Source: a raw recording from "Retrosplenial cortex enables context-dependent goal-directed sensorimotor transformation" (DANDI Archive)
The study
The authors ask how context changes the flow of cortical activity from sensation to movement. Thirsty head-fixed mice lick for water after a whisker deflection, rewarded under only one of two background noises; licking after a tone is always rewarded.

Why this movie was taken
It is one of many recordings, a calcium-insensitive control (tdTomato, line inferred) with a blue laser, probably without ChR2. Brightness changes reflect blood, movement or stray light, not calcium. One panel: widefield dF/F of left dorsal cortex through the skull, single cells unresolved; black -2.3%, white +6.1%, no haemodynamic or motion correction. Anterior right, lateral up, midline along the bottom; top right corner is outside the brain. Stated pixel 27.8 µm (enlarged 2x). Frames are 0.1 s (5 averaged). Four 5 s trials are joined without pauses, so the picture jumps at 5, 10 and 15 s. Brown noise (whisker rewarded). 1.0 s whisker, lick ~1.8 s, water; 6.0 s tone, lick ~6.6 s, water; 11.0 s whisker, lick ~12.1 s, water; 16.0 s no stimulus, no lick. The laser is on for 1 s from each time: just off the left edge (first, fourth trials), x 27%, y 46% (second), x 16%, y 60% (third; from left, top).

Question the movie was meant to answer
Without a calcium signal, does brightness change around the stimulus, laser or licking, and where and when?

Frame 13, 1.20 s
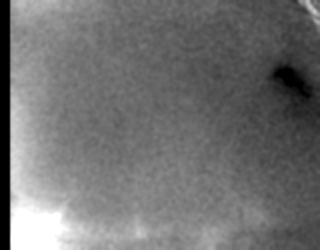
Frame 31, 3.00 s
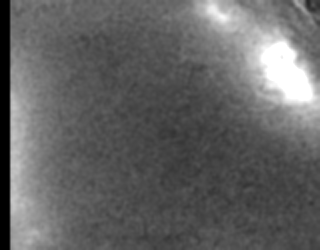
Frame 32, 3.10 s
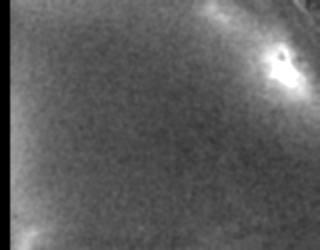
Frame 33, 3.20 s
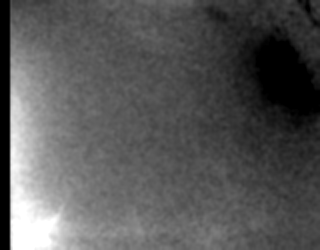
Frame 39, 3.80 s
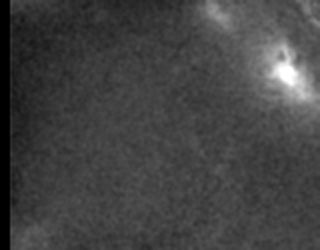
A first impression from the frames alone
Brain reaches nearly the same displaced position 0.1-0.3 s after either cue and holds it until the lick. Seen: the margin flips from above to below scale after whisker, tone and whisker. Each time it leaves a similar oblique dark core while the posteromedial corner brightens. The change deepens into a sustained state before the lick, and lasts longer in the trial with the later lick. The fourth trial, with the laser pulse but no cue or lick, shows no such flip. Inference: this is a stereotyped bracing or orofacial preparation set off by the cue, rather than random jitter. From memory of other work in head-fixed mice, abdominal muscle contraction can shift the brain inside the skull just before locomotion, so trunk bracing is a candidate beside startle, whisking or jaw opening. In a calcium recording this cue-to-lick signal would look like frontal preparatory suppression, which matters for a study of the path from sensation to movement.

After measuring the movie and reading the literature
Early lick movement probably shifts brain picture
In two mice whose brain glow does not report neural activity, the front and side edge of the brain image darkened within about 0.3 s of a whisker or tone cue in all 10 trials where the mouse then licked, usually together with tissue outside the brain, so it is most likely early lick movement and not brain activity, though no face video was available to confirm this.

A mouse that feels or hears its cue starts to move before its tongue reaches the spout. In these calcium-insensitive control movies a large change in the brain picture appears in that interval, and early lick movement is its likeliest cause. Face or body video and raw frames, needed to prove that, were not available.

The observation holds in 3 of 3 cued trials. Within 0.1-0.3 s the anterolateral edge goes from the top of the display range to, or near, the bottom; the posteromedial corner brightens and the non-brain corner darkens. The uncued fourth trial, with laser, stays flat. Clipping hides true depth and any plateau. Unclipped maps agree across cued trials (0.68-0.98 broad, 0.49-0.54 fine), with vessel-edge pairs before the lick. This fits a similar shift, not a proven identical position.

It repeats. In five movies from two mice, edge and outside corner fall together in 9 of 10 lick trials and 0 of 10 others at 0.2-0.3 s, before any recorded lick. A later window gives 10 and 0. Other thresholds give 8-10 and 0-1.

Several results cut against a clean reading. The one failure is the only lick trial without a laser; its corner falls later. The edge alone also falls in 2 of 10 no-lick trials, one a missed whisker. Only three missed whiskers exist, one flat and two with smaller edge falls, so response against stimulus is weakly tested. One restless movie meets the joint test at 10 of 160 cue-free onsets; elsewhere it is 1 of 270. Fine maps agree poorly in the second mouse. The task's no-lick window makes pre-cue time quiet.

The interpretation needs two corrections. The time before spout contact is not movement-free: the paper puts jaw opening about 103 ms after a rewarded whisker, whereas these licks come at 0.4-1.1 s. And the state does not simply end at the lick; half recovery follows it by 0.2-3.3 s. Separate bracing or a moving shadow remain possible. Blood is too slow and would not explain the outside corner.

Averaging and joining did not create the change; clipping exaggerates its switch-like look.

The general point is known: one paper states that chewing and licking are among the strongest drivers of brain movement. What is added is timing and place in this preparation. The source analysis focuses on the first 120 ms, largely before jaw opening, with tdTomato controls, so its early result is not challenged. The caution is for later brightness at the anterolateral edge.

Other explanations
1. Trunk bracing or abdominal push separate from the lick: 14%. For: fast, sustained, whole-field. Against: the joint fall was in 0/10 no-lick trials and often outlasts the lick. No body measure, so not excluded.
2. Startle or reflex to the cue: 5%. For: 2 of 3 missed whiskers show a smaller AL fall. Against: one missed whisker (rec_16214344, 6 s) shows none, and 0/3 meet the joint test; those two are in a movie where AL often flips spontaneously.
3. Blood volume as main cause: 3%. For: smooth field and brightening veins; it may add later. Against: about 8% swings within 0.1-0.3 s, also outside the brain, with vessel-edge pairs.
4. Laser or coil light: 1%. Against: laser trials without a lick are 0/7 for the joint test; tone trials have no coil pulse; AL and corner fall without laser in rec_16214363, though its corner falls later.
5. Moving shadow or stray light from face or paw: 10% as main optical cause. It overlaps the main explanation, since lick movement could cast it. For: the non-brain corner changes and most of the change is smooth. Against: matching vessel-edge pairs, which are weak.
6. Joins, projection, averaging or excerpting: could not create the change. Flips start 1 s after joins. Averaging of 5 frames (15 in rec_16214363) only blurs onset by about 0.1-0.15 s. Subtracting a per-pixel 25th percentile sets the zero, and clipping makes the flip look all-or-none and hides its depth. Excerpting can bias the counts, because few trials were chosen for display.

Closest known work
Nearest: PMC12119086 (opened). It says many body movements move the brain relative to the skull, with locomotion onset, chewing and licking (masseter) strongest, and measures activity-independent GFP changes in behaviour. Differs: mainly two-photon through windows; the licking remark is stated as experience, with no cue-aligned time course in the passages read. Left as new: only the timing and place here, an anterolateral-edge change 0.1-0.3 s after cue in lick trials of two mice.
PMC8285666 (opened): similar whisker task with tdTomato widefield controls, anticipatory lick movements in hits, small midline and frontal tdTomato signals, and orofacial suppression supported by spiking. Differs: delay task, averaged maps, no edge flip in the passages read.
PMC13313688 (source, opened): jaw timing and control mice, as above.
PMC7318612 (abstract only): motion artefacts inevitable in awake multiphoton imaging.
The first reader's abdominal-muscle paper was not found in three targeted searches; it stays an untested lead.

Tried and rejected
Displacement in pixels: not measured, because only clipped dF/F is supplied. Bandpass energy over time was a weak indicator: it rose 10-40% in the main movie but stayed near 1.0 in rec_16214347, so I used template projection. AL alone was rejected as a detector: it falls >2% at 41 of 430 cue-free onsets and in 2 of 10 no-lick trials. The joint test replaced it; because its thresholds followed viewing, I give a threshold sweep and no significance claim. My first window (0.25-0.65 s) overlapped some licks, so a 0.2-0.3 s window was added; it lowers the lick count from 10/10 to 9/10. 'Lasts longer with a later lick' holds loosely in the main movie, not across movies. One further search was refused.

